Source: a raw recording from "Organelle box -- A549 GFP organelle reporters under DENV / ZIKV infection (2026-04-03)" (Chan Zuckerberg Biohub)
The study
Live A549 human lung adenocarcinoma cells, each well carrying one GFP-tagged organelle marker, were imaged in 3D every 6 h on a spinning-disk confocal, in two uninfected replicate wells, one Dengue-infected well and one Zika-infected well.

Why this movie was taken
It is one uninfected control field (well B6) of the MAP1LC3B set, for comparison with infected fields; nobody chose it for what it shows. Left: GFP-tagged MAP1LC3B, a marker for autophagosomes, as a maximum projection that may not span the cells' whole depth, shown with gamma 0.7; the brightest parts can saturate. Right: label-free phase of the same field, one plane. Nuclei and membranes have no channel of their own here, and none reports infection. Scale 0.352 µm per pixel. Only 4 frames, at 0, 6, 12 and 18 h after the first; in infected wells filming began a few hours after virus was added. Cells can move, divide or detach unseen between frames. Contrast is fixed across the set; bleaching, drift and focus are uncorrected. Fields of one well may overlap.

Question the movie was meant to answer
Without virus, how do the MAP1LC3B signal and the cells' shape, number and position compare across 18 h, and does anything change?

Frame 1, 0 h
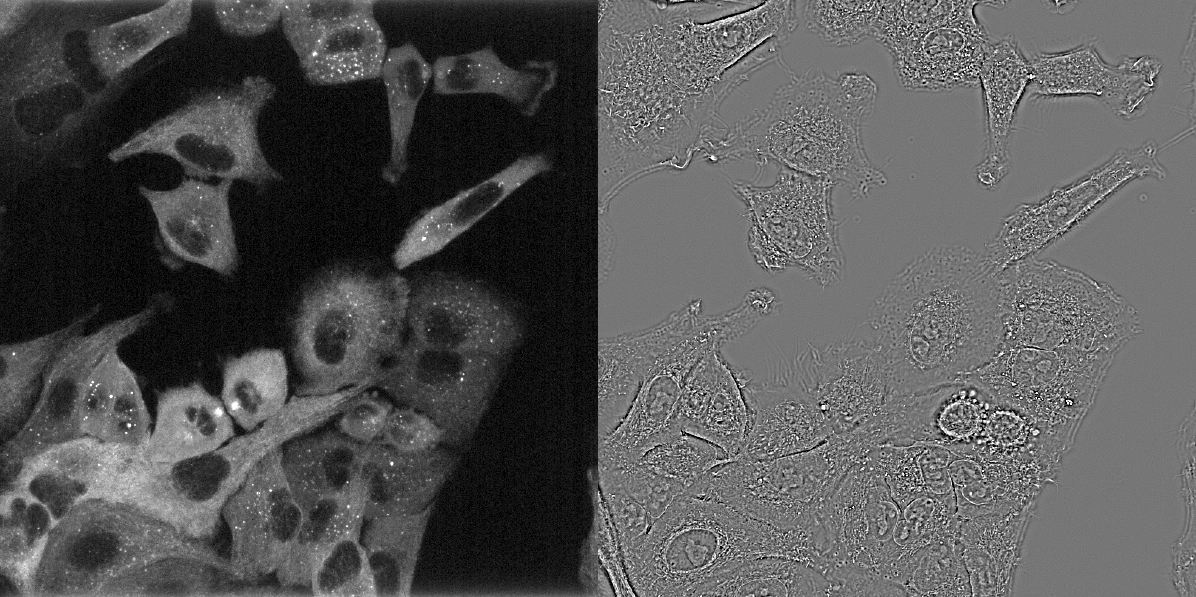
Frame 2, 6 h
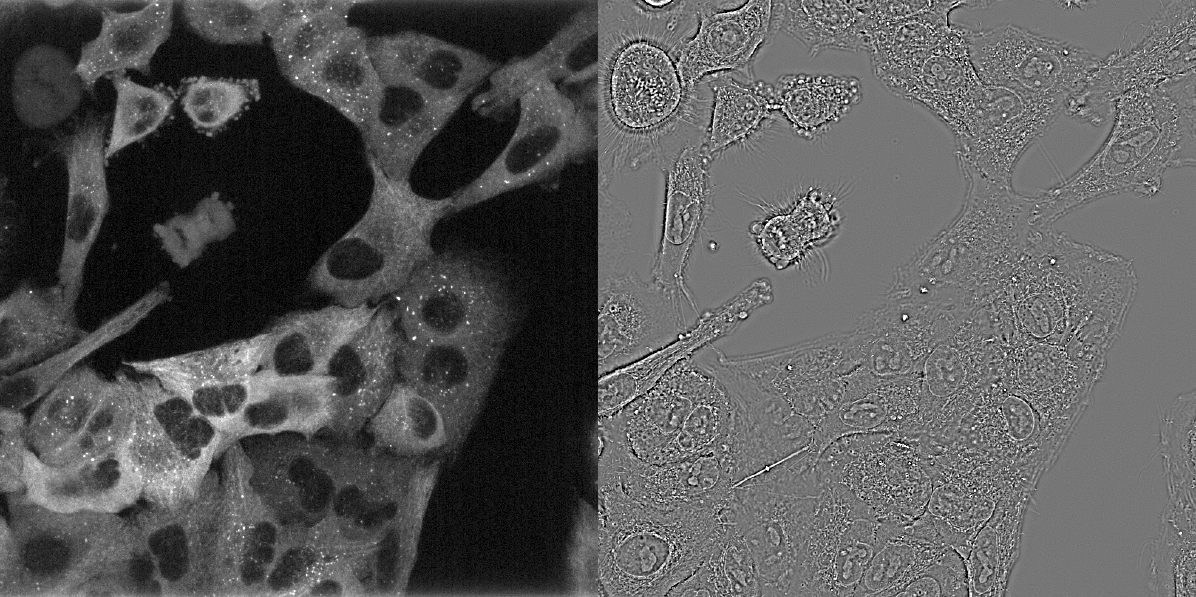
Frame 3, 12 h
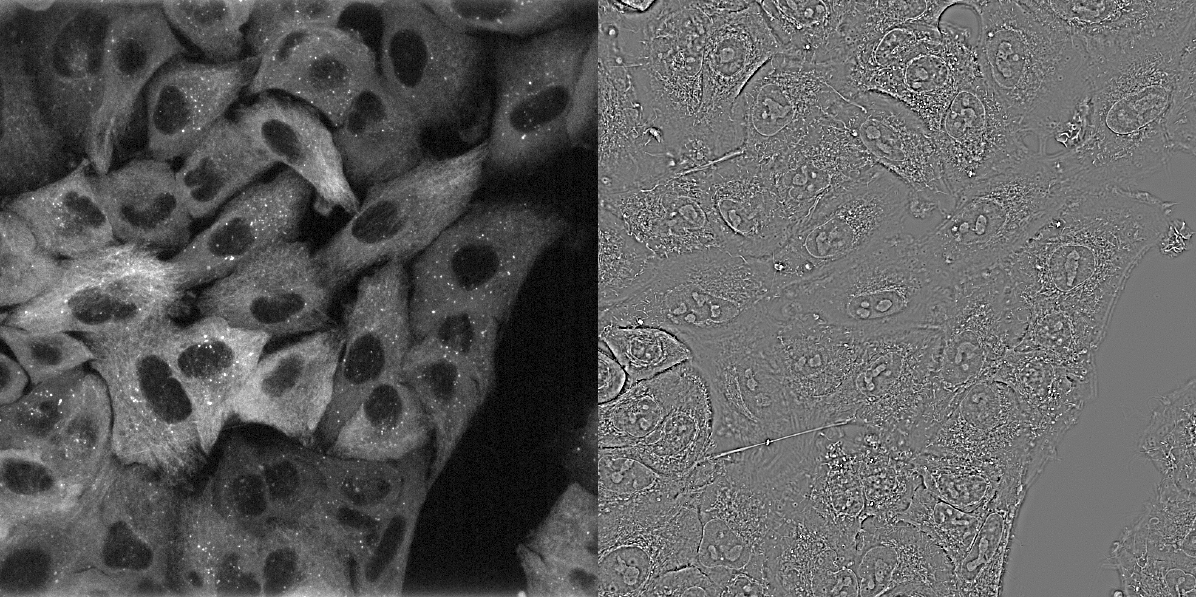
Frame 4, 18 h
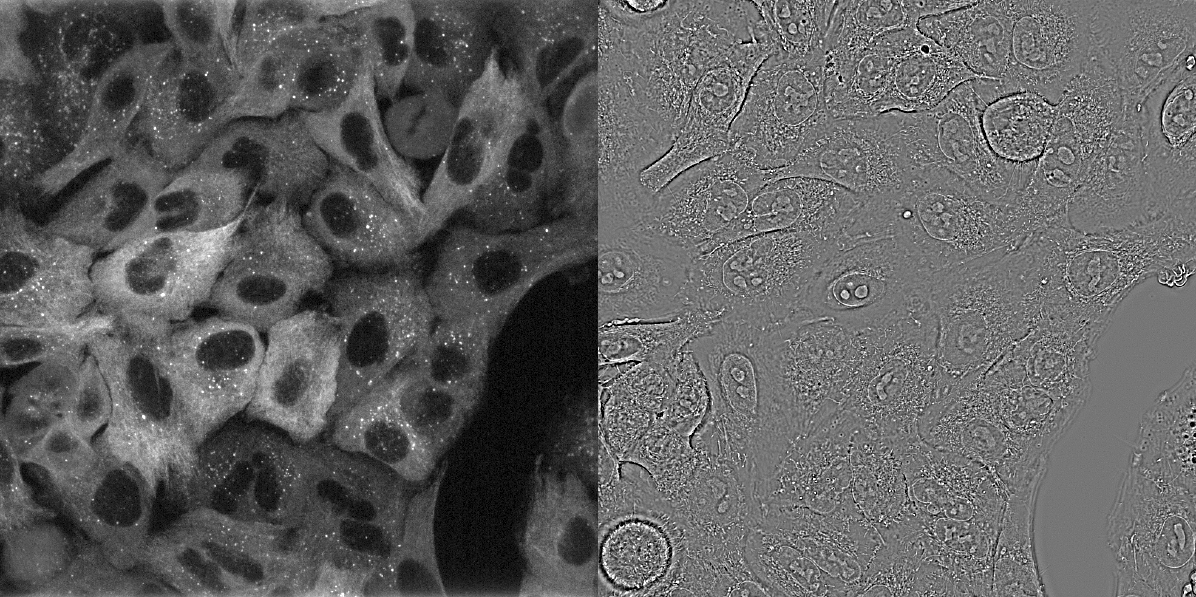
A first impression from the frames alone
The two clearest gains in LC3B puncta are in dim cells with abnormal nuclei. Seen: at 18 h these two cells show dense fields of small, distinct puncta, and both have an abnormal nuclear outline (a ring; several lobes or nuclei). Bright neighbours with smooth oval nuclei have fewer distinct puncta or stay diffuse. Inference: cells with misshapen, possibly polyploid or aneuploid nuclei could carry more autophagosomes through proteotoxic stress, DNA damage or lysosomal saturation. From other work, aneuploidy can raise autophagy and burden lysosomes. Alternatives are easier spot detection on a dim background, slightly sharper focus at 18 h, thin flat cytoplasm, and coincidence, since other lobed nuclei (the slit nucleus at 18 h, the bright group at 6 h) do not all have many puncta.

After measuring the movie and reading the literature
LC3B dots rise, not clearly linked to nuclei
Two dim patches of uninfected lung cancer cells gained many LC3B dots between 12 and 18 h, but across four movies such gains were about as common in cells scored as round-nucleus (5 of 33) as in those scored as odd-nucleus (4 of 24).

A first reader saw two dim places fill with small LC3B dots by 18 h in an uninfected field, noticed odd nuclei at both, and wondered whether abnormal nuclei burden autophagy.

What came out against the idea first. Among 57 nuclei linked between successive frames in four uninfected movies, dot density rose by at least 1 per 100 µm2 in 5 of 33 round and 4 of 24 abnormal ones. Over 239 scored nuclear objects, ranked within movie and frame and adjusted for brightness, abnormal outline did not predict dots (r 0.105, P 0.12), and in the main movie the sign was reversed. The tests that would show a cause (DNA stain, LAMP1, bafilomycin) cannot be run on these data.

What is real is the rise. Spots go from 2 to 29 in the ring-nucleus cell and from 6 to 30 over the two sides of the lower patch, with cytoplasm about equally dim, over a range of thresholds. None of 14 linked nuclei in the main movie rose as much (largest +0.79, against about +2.5), so these may well be its clearest gains; most cells could not be linked. They are not the richest places: 6th and 7th of 30 at 18 h. The 'multilobed' cell is probably two neighbours, since phase shows a border between the nuclei.

Some results favour a link. Mask solidity gives r -0.137 (P 0.038), carried by the other three movies. An unblinded 18 h comparison gave 2.04 against 1.23 (P 0.016), and dim cells alone P 0.033. At a stricter gain cut it is 3 of 33 against 4 of 24. All are uncorrected, cells recur between frames, and shape classes are noisy: one cell changed class between frames.

Could the imaging make it? The maximum projection may miss part of the depth, and a haze in the ring's hole at 12 h suggests local focus could contribute. Field-wide focus does not explain it: spot profiles are alike in all frames, and broad-band signal rises too. Injected spots are found twice as often in dim as in bright cytoplasm, which biases comparison between cells but not within a cell of unchanged brightness.

I conclude that ordinary basal variation is the best account. Dots count LC3B structures only; formation and slow clearance are not separated, and ploidy is unseen. The general idea is in print: trisomic human cells carry more LC3 foci (PMC8253785), and ring nuclei mark chromosomal instability (PMC10822581). What is left as new is a weak, unproven association.

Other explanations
1. Misshapen or aneuploid nuclei accompany or drive more autophagosomes (about 15%). For: the solidity trend, the unblinded 18 h differences, and human trisomic cells with more LC3 foci (PMC8253785). Against: no link in the main movie; gains equally frequent in round nuclei. Needed and not possible here: DNA stain, LAMP1, bafilomycin.

2. Local focus, or a projection that misses part of the depth, hid the puncta at 12 h (about 30% as a contributor, overlapping the main account). For: an unresolved haze in the ring's hole at 12 h; phase texture of the pair differs between frames. Against: mean spot profile is alike in all four frames (0.49-0.51 of peak at 1 px); broad-band signal also rises in the ring (sd 2.37 to 3.24) and pair (2.38 to 2.84). Needs the raw z stack.

3. Easier detection on a dim background (about 10% as main cause). For: injected spots of peak 0.2 are found at 47-50% in dim and 25% in bright cytoplasm. Against: the rise comes at nearly unchanged brightness; a linear threshold gives the same null (P 0.12).

4. Thicker, compact cells give more puncta per projected area: untestable here; could produce the weak shape trend.

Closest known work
Nearest: PMC8253785 (passages opened): human cells with a gained chromosome have more LC3-positive foci, nuclear TFEB and more lysosomes. Same: extra LC3 puncta with abnormal genomes. Differs: defined trisomies with flux assays, not nuclear outline in untreated A549 cells.

PMC10822581 (passages opened): ring-shaped (toroidal) nuclei are a chromosomal instability marker, detected in 80% of screened lines, with cytosol in the void. Differs: no LC3 counts in the passages read.

PMC8414588 (passage opened): review saying lysosomal dysfunction may lead to toroidal nuclei, citing Almacellas 2021 (PMC8032240, tried, not in the open collection).

PMC9107791 (passages opened): nuclear holes filled with cytoplasm go with raised autophagy. Differs: yeast, genotoxic drugs.

PMC13455339 (passages opened): paclitaxel-made multinucleated cells have raised p62 and autophagy genes. Differs: drug-induced, breast and ovarian lines.

Left as new: only an unproven weak association between spontaneous nuclear outline and basal LC3B puncta in A549.

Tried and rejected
Spot threshold 15: too noisy, negative peaks are about half of detections. Simple nuclear masks: picked up gaps between cells, so objects were hand-curated; some merge two nuclei. Unblinded, unmatched 18 h test (P 0.016): became P 0.12 when ranked within movie and frame at three time points, and 0.125 for 18 h alone. Frames 2-3, classed from median-filtered images with most puncta removed: P 0.43.

Withdrawn counterexample: an A6_1 cell going about 15, 28, 44 spots was called round in my first draft, but its mask was classed round at 6 h and abnormal at 12 h, so a check counts it as abnormal. Shape classing is therefore noisy. Some other 'round' gainers in a check also look slightly indented by eye. The 'main pair' circle in a check was misplaced on bright cells and is discarded.

